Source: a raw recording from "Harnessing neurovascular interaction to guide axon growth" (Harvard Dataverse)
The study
The authors grow microvessels from human brain endothelial cells (hCMEC/D3, unlabelled) and GFP-labelled human brain vascular pericytes in a collagen/hyaluronan hydrogel inside a microfluidic device, for use in spinal cord repair. No neurons or axons are described in this assay.

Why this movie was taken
It is one of many fields recorded in a permeability assay. 4-kDa FITC-dextran is perfused through the gel, outside the vessels, with or without thrombin. The file name says static (read as cultured without flow) and names no thrombin; the paper gives day 5 of culture. Grey is 488 nm fluorescence, which shows GFP (bright cells) and dextran (diffuse) in the same channel; cells or lumens that exclude dye would look dark. It is a single confocal plane, about 630 µm wide (0.82 µm/pixel), and need not contain a lumen. There are 72 frames at 60 s steps: frames 1-60 cover 0-59.0 min, then after a pause frames 61-72 cover 65.4-76.4 min. Perfusion onset and pump rate are unrecorded. Frames are smoothed and shrunk, with fixed contrast and gamma 0.7, and are not registered, so gel or focus drift can move cells or take them out of the plane.

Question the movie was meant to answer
How does dextran fluorescence change over time in the gel and inside any vessel lumens, without thrombin?

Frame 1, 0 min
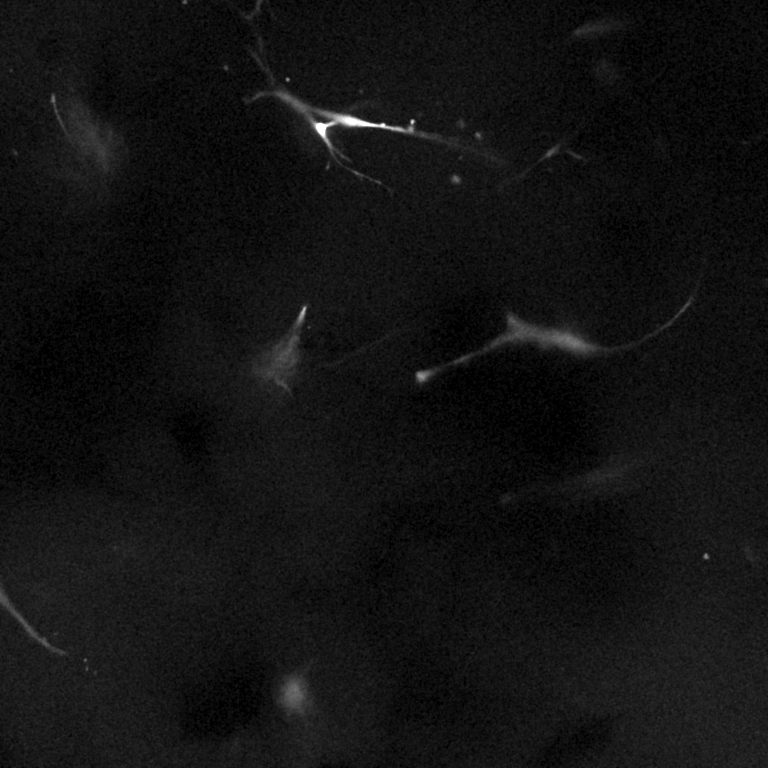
Human brain pericytes and endothelial cells share a collagen/hyaluronan gel here, rebuilding the wall of a brain microvessel. In such co-cultures the endothelial cells assemble into tubes sealed by cell-cell junctions, while pericytes lie along them, spread long processes over the wall and help stabilise it. The 4-kDa dextran tests that seal from outside: it is small enough to diffuse readily through the gel's water-filled pores, so a tight wall should keep a lumen darker than the gel around it, and a leaky one should let it fill. This field serves as a condition without thrombin, which in other endothelia contracts cells and opens junctions.

At the start, the GFP pericytes dominate. They are spindle-shaped or branched, with slender processes reaching up to about 100 µm or more into the matrix, one ending in a swollen tip, as expected of well-spread, adherent cells. Small bright dots near the brightest cell are probably shed fragments or cross-sections of processes. The gel carries only a faint, uneven haze, so little dextran has probably arrived. Soft darker patches, including one beside the central pericyte, could be unlabelled endothelial structures excluding dye, but no sharp wall outlines a lumen, and uneven background could explain them.

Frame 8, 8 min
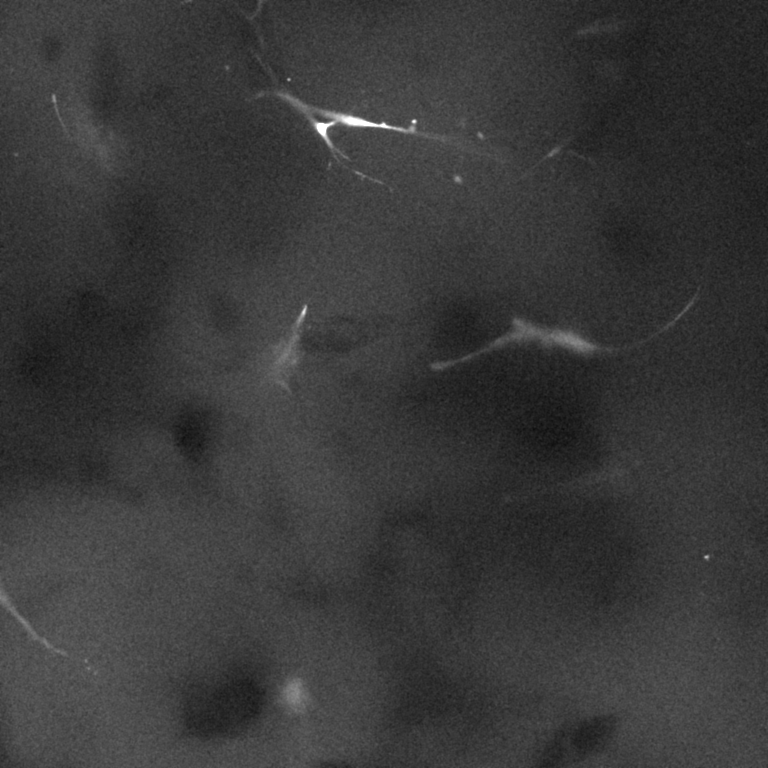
Dextran is now entering the gel, faster with each minute: the matrix signal rises little at first, then about four times faster by 8 min. The lower left leads, followed by the lower right and then the gel around the brightest pericyte, while the right edge stays dimmest. A 4-kDa dextran diffuses at about 150 µm²/s in water (PMC3821608), so it would need tens of minutes to cross the whole field. Yet opposite sides start only a few minutes apart, so flow or entry from above or below the plane probably contributes.

Against this haze, dye-poor structures emerge. The earlier dark patches, notably one beside the central pericyte, gain contrast and clearer edges, so exclusion by cells or lumens now looks likelier than uneven background. A lens-shaped, dark-rimmed profile also appears beside the fan-shaped pericyte, perhaps an endothelial cell or small vessel wall. A faint GFP thread, about 70 µm long, ran along its lower margin in the first minutes and is now nearly lost in the dye. A pericyte process may therefore lie against this cell.

The central-right pericyte's swollen process tip ends about 14 µm nearer its cell body. It creeps about 5 µm in 5 min, then jumps about 8 µm in the next minute, while the bulb dims to roughly a third and the shaft does not. The bulb probably left the plane; retraction is less likely.

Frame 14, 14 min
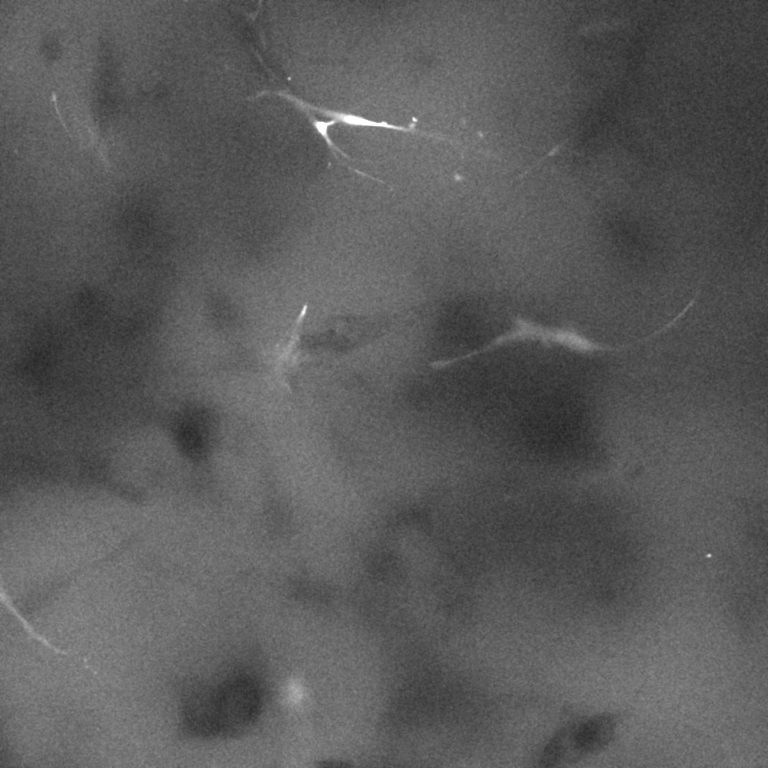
Dextran is loading the gel near its fastest pace, with no plateau yet. Since 8 min the signal has roughly doubled around the brightest pericyte, at the lower right and at the upper right alike, and has risen almost as much at the lower left. The upper right keeps about half the signal of the gel near the brightest pericyte, so it is dimmer but not filling more slowly; shading or dense cells could explain that.

The rising dye now outlines finer structures. The lens-shaped profile gains a grainy interior and a tapering extension, which suits an elongated endothelial cell with dye-excluding cytoplasm at least as well as a small vessel. A thin dark strand crosses the lower-left matrix, probably a cell process or narrow sprout. The larger dark patches brighten but stay darker than the gel. Slow leakage into lumens could do this, but so could out-of-plane dextran over dye-excluding cells, and no clear lumen separates the two.

The swollen process tip now holds its position, so sustained retraction looks unlikely. Pericytes keep their shapes; dimmer ones stand out less mainly because dextran shares their channel.

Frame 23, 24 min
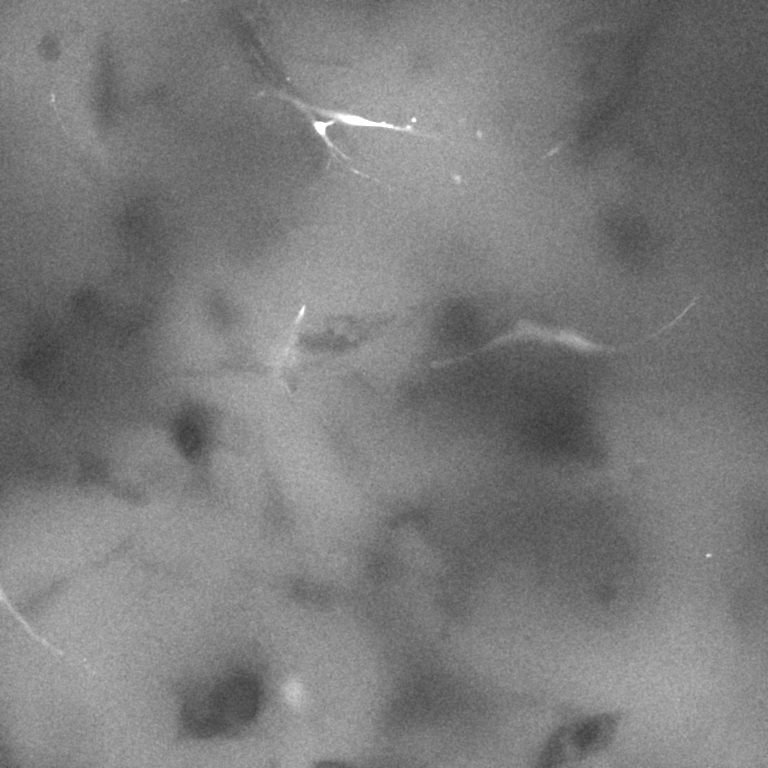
Dextran keeps accumulating in the gel, but the rise is already slowing: each minute now adds little more than half of what it did around 8 min. Every part of the matrix gains about 45–65% since 14 min, least at the lower left, which led at first. The upper right keeps its fixed share, about half the signal near the brightest pericyte, so it is not lagging; cells blocking dye, shading from material above the plane or uneven illumination are better explanations.

The dye continues to reveal a network by exclusion. A dark strand, traceable since the first 10 min, runs along the brightest pericyte's upper process with GFP filaments lying in it. This may be an endothelial extension with the pericyte spread over it. The lens-shaped cell sharpens. The lower-left dark body shows two lobes, suggesting adjoining cells rather than one open lumen. The large dark region below the central pericyte has kept the same proportion of gel signal since 14 min. A lumen filling slowly should have gained on the gel, so its brightening is probably out-of-plane dextran.

Pericyte bodies stay in place. Their finest processes fade, probably through lost contrast, slight defocus or bleaching rather than retraction.

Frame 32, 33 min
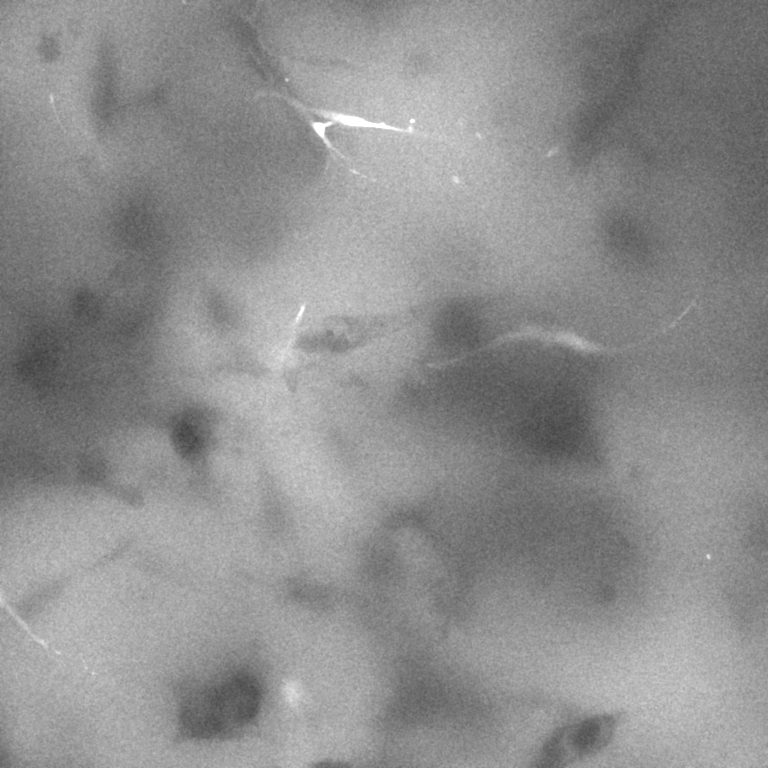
Dextran is still accumulating in the gel, more slowly but without a plateau: the matrix has gained about another quarter since 24 min, less at the lower left. Supply has probably not yet come to equilibrium with the matrix. The lower left no longer leads; the lower right and the gel around and below the brightest pericyte are now as rich. The upper right gains in proportion and stays at about half. That pattern favours fixed causes such as cell-dense regions or shading over slow diffusion.

The dye-poor cells keep excluding tracer. The lens-shaped cell beside the fan-shaped pericyte shows a clearer mottled interior, and its thin extension runs toward the rounded dark body near the central pericyte, perhaps linking endothelial neighbours. Its pale specks could be internalised dextran, but gel seen between folds would look similar. At the lower right, a darker oval inside a paler surround could be a cell body or a small vessel in section. The large dark patches lighten only in step with the gel, which argues against slow filling of a lumen, though a solid cell and a tight lumen would look alike.

Pericytes hold their shape and position. The lower-left process shows more beads along its course, probably a slight focus change rather than growth.

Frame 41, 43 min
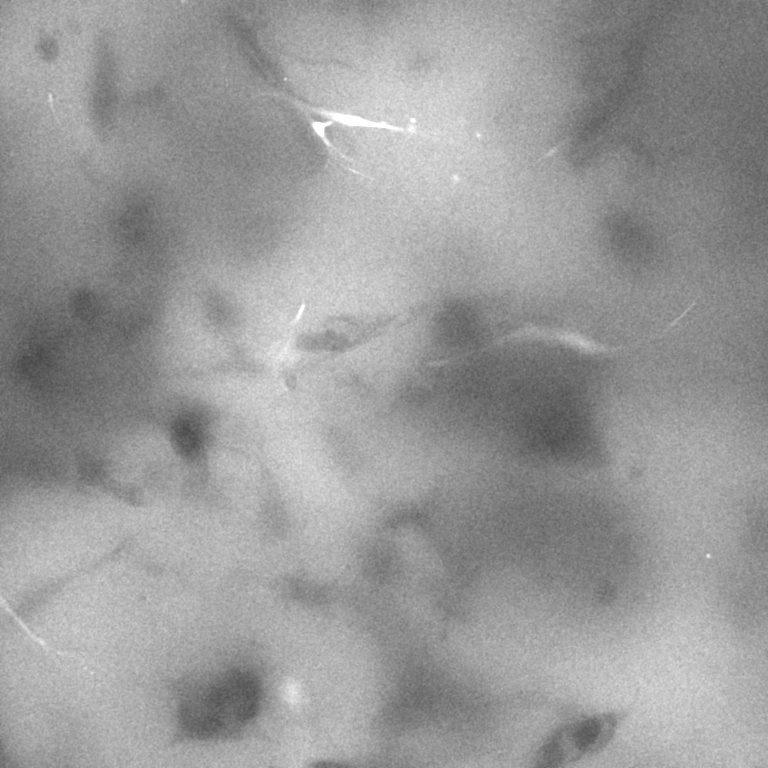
Dextran loading continues to slow but has not stopped. Since 33 min the matrix has gained about 13% around the brightest pericyte, 11% at the lower right and 9% at the lower left, about half the previous interval's gain. The upper right remains dimmer but gains as much in proportion. A fading difference between supply and gel would slow the rise this way.

The dye-poor cells still exclude tracer. The lens-shaped cell's extension can be followed to the rounded dark body, which suggests contact between neighbours but shows neither a junction nor a shared lumen. At the lower right, the darker oval stands out inside a paler body with a dark outline. This could be a nucleus within a cell, or a small lumen, but one plane cannot decide. No large dark region gains on the gel, so there is still no sign of abrupt or slow filling.

Pericyte bodies hold still. A short process at the upper right looks longer, while the lower-left process keeps a broken, beaded end; slight focus drift explains this better than growth.

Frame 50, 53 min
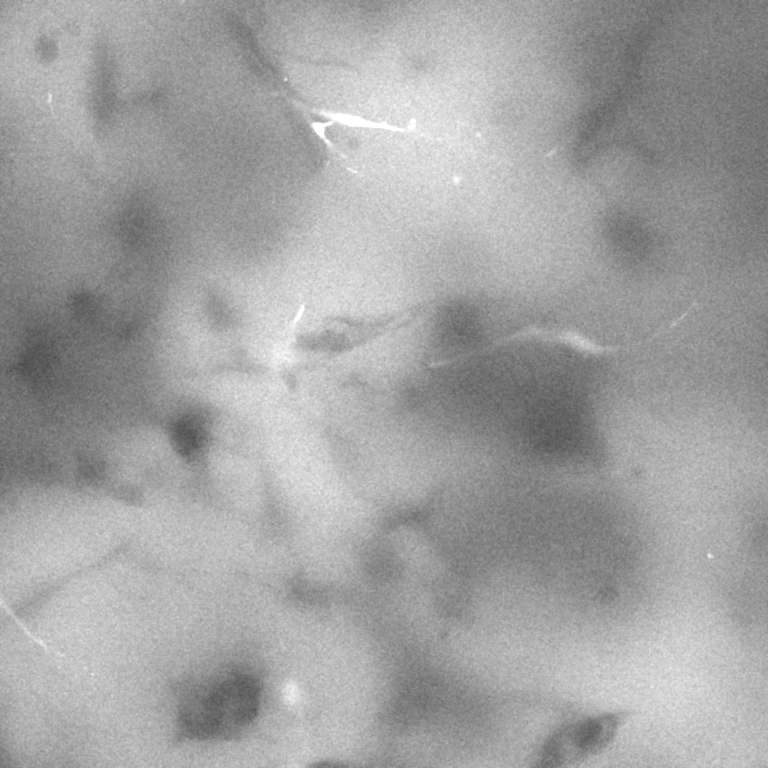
Dextran in the gel is still rising, though slowly and without a true plateau. Since 43 min the matrix has gained about 9% around and below the brightest pericyte, 8% at the lower right and 5% at the lower left, so supply still slightly exceeds loss. The upper right stays dimmer but gains about 9% too, as expected if fixed shading or dense cells, not diffusion delay, set the pattern.

The dye-poor cells keep their profiles. The lens-shaped cell's extension resolves into two thin dark lines converging toward the rounded dark body. These could be paired processes, the edges of a folded sheet, or the walls of a very narrow tube; the gel-like brightness between them does not show a sealed lumen. An early GFP thread ran close beside the lower line, so a pericyte process may accompany it. The large dark regions brighten only in step with the gel, so neither an abrupt leak nor slow filling appears.

Pericyte bodies stay put. The brightest one's lower process looks more broken while the central one's sharpens, which fits a small focus shift better than remodelling.

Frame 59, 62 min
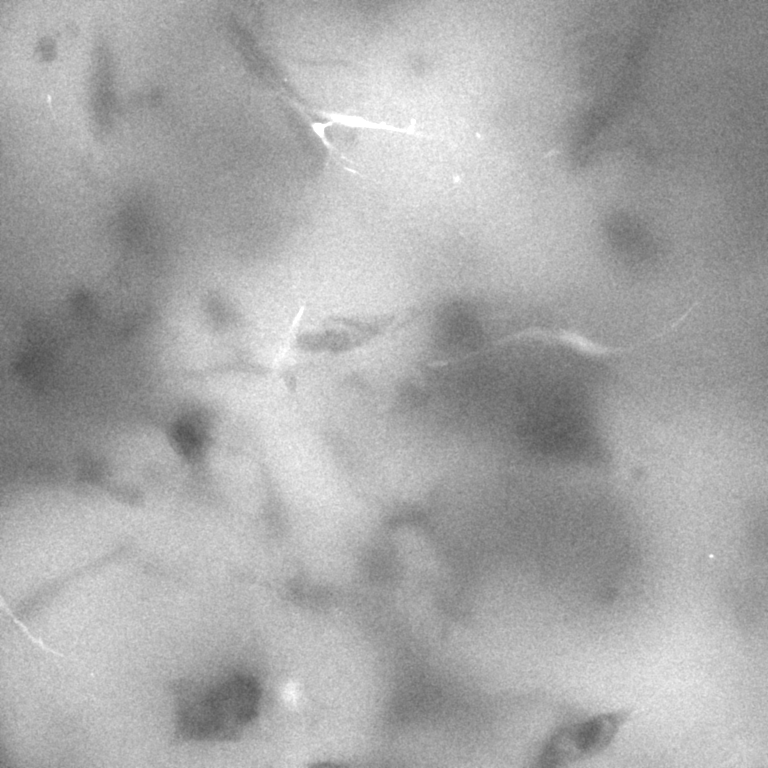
Dextran continues its slow rise. The matrix gains about 6% around the brightest pericyte and about 5% at the lower left and lower right since the last note, roughly 0.6% per minute, so supply and gel are approaching balance but have not reached it. The recording clock puts this frame at 58 min, just before the pause.

The dye-poor cells still exclude tracer. The large dark region below the central pericyte lightens by the same proportion as the gel, as it has since about 14 min. A lumen filling slowly through its wall should gain on its surroundings, so out-of-plane dextran over solid cells or a tight lumen fits better. The lens-shaped cell keeps its mottled body and its paired extension toward the rounded dark body; this thin trace looks fainter here, but it flickers from frame to frame near the noise and gives no evidence of retraction.

The fan-shaped pericyte shows a continuous thin process down to its base, and the other pericyte bodies stay fixed. Changes in fine processes at this scale are too small to separate from noise and slight focus movement.

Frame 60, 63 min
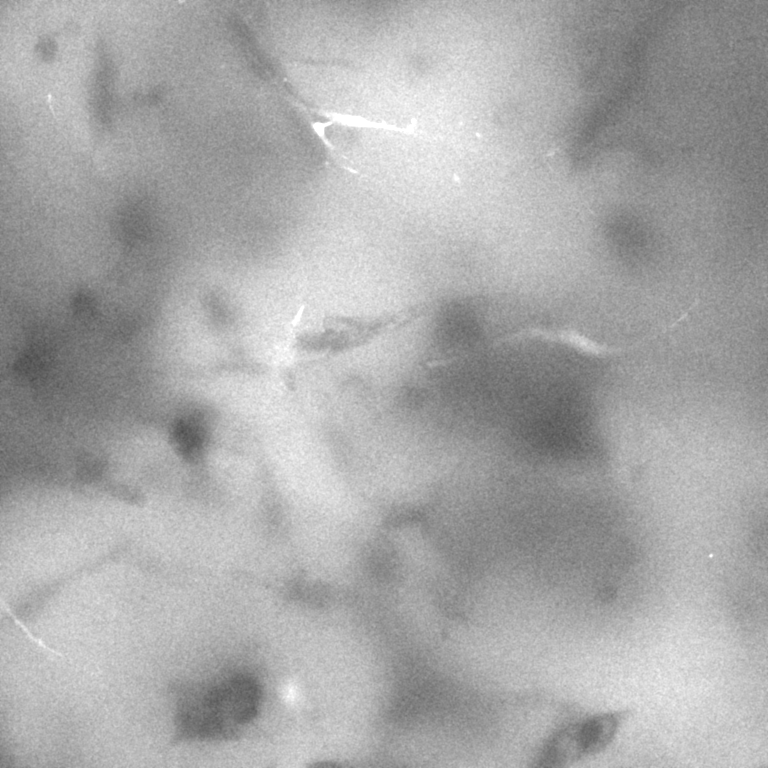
The tissue did not measurably change in this minute. Dextran gains about half a percent in the gel, continuing its slow rise, and the large dark regions keep their proportion to the gel, with no sudden barrier failure. On the recording clock this is 59 min, the last frame before the pause.

The lens-shaped cell's thin extension again reaches toward the rounded dark body along the same course. It looks more distinct here than a minute ago, but differences of this size occur between any two neighbouring frames, so they reveal neither retraction and regrowth nor a definite focus shift. No sealed lumen is visible along it.

The fan-shaped pericyte's process and the central pericyte's process look patchier, within the same variation, and both cells stay in place. The dark oval at the lower right keeps the same contrast; nucleus and small lumen remain unresolved.

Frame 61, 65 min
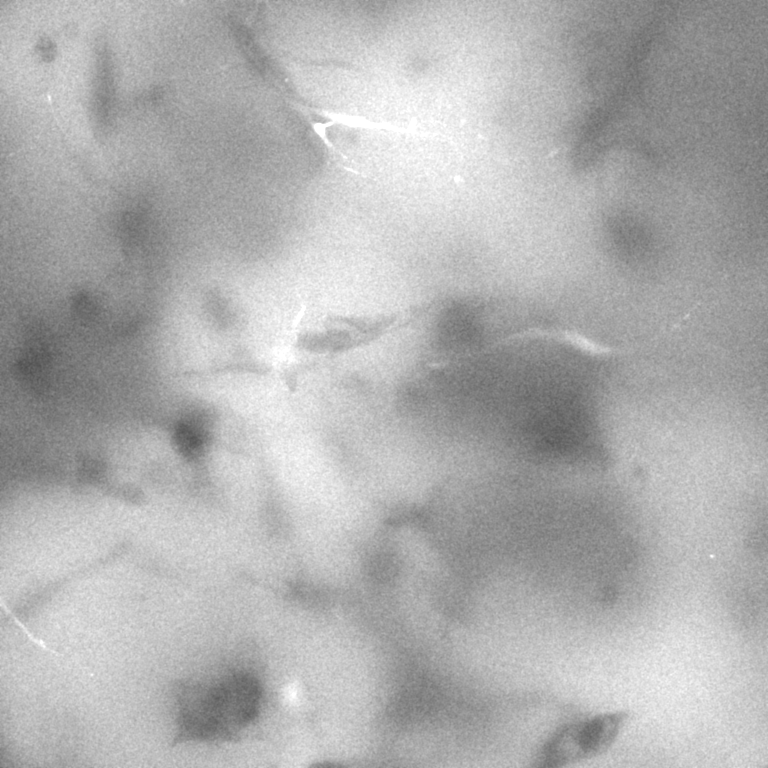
The gel took up more dextran while recording was paused. About 6 min separate this frame from the last one (59 to 65.4 min on the recording clock), and the signal is 5–8% higher almost everywhere, including the lower left and most dark regions. The earlier slow rise would add about 4%, so loading probably continued; a small change in focus or detection during the pause could add the rest. Because dark regions and gel brighten by similar proportions, the step is not selective filling of a lumen.

The fan-shaped pericyte's base resolves into a compact, star-like body while its upright process thins. With cell bodies within about 1 µm of their earlier positions, a small focus shift is likelier than growth.

The pericyte's surroundings are unchanged. A thin dye-excluding strand runs away from its base, opposite the lens-shaped cell, and a short dark spike points below, both present well before the pause. The pericyte may therefore sit where endothelial processes meet. However, the spike lies beside a short GFP-bright prong seen at the start, so it could be part of the pericyte itself, and overlap in depth could give the same picture.

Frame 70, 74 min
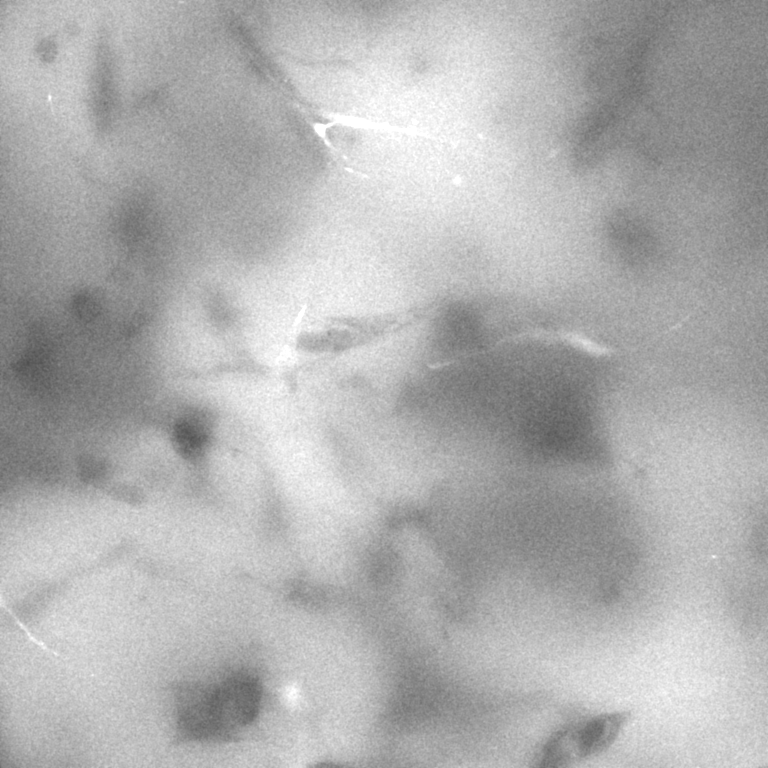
The gel has reached a plateau. Since recording resumed at about 65 min, dextran has gained almost nothing in most of the matrix, whereas before the pause it was still rising by about 0.5% per minute. That is an abrupt stop for a curve that had been flattening gradually, so the dye supply or its flow may have changed during the pause; simple equilibration is the alternative.

The large dark regions keep their contrast with the gel, in nearly the same proportion as at 14 min. A lumen freely open to a 4-kDa tracer should have nearly equalised by now, and a slowly leaking one should have gained on the gel, so this persistence argues against both if any of them is a lumen. Solid cells or shading would look the same, however, so the field cannot measure barrier tightness.

The central pericyte's process is now continuous from its bright body to a small hooked end beside the rounded dark body, and the fan-shaped pericyte's upright process sharpens again. With both cells in place, a focus shift remains likelier than outgrowth. The lens-shaped cell's extension is again traceable toward that dark body, and the strand and spike at the fan-shaped pericyte's base persist unchanged, so they are lasting structures, though what they are remains unconfirmed.

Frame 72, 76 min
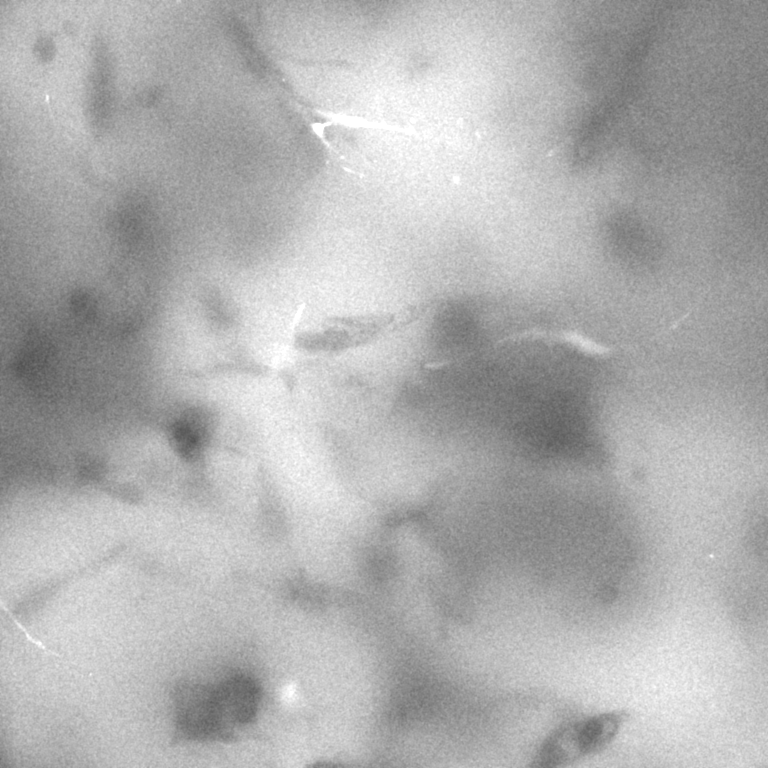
The gel and its cells end the recording at a steady state. Dextran shows no further rise in the matrix around the brightest pericyte or across the lower left, and the large dye-poor regions neither fill nor clear, so supply and spread look balanced, with no abrupt leak.

The central pericyte's process, continuous at 74 min, loses its middle stretch beside the rounded dark body, while its bright body and hooked tip remain. Pericytes and dye-poor cells together shift about 1.5 µm the same way in the last minute, so gel or stage drift, with a small tilt or focus change, explains this better than the process breaking. The lens-shaped cell's extension also becomes patchier. At the lower right, the dark oval stays enclosed by paler material within a dark outline. The paler part has held close to 60% of the gel signal since about 14 min, so it shows no continuing dye entry; a thick nucleus inside thin cytoplasm is probable, though a small lumen remains possible.

Overall, this field shows dextran loading the gel and levelling off, but without a proven lumen it cannot measure endothelial barrier tightness.

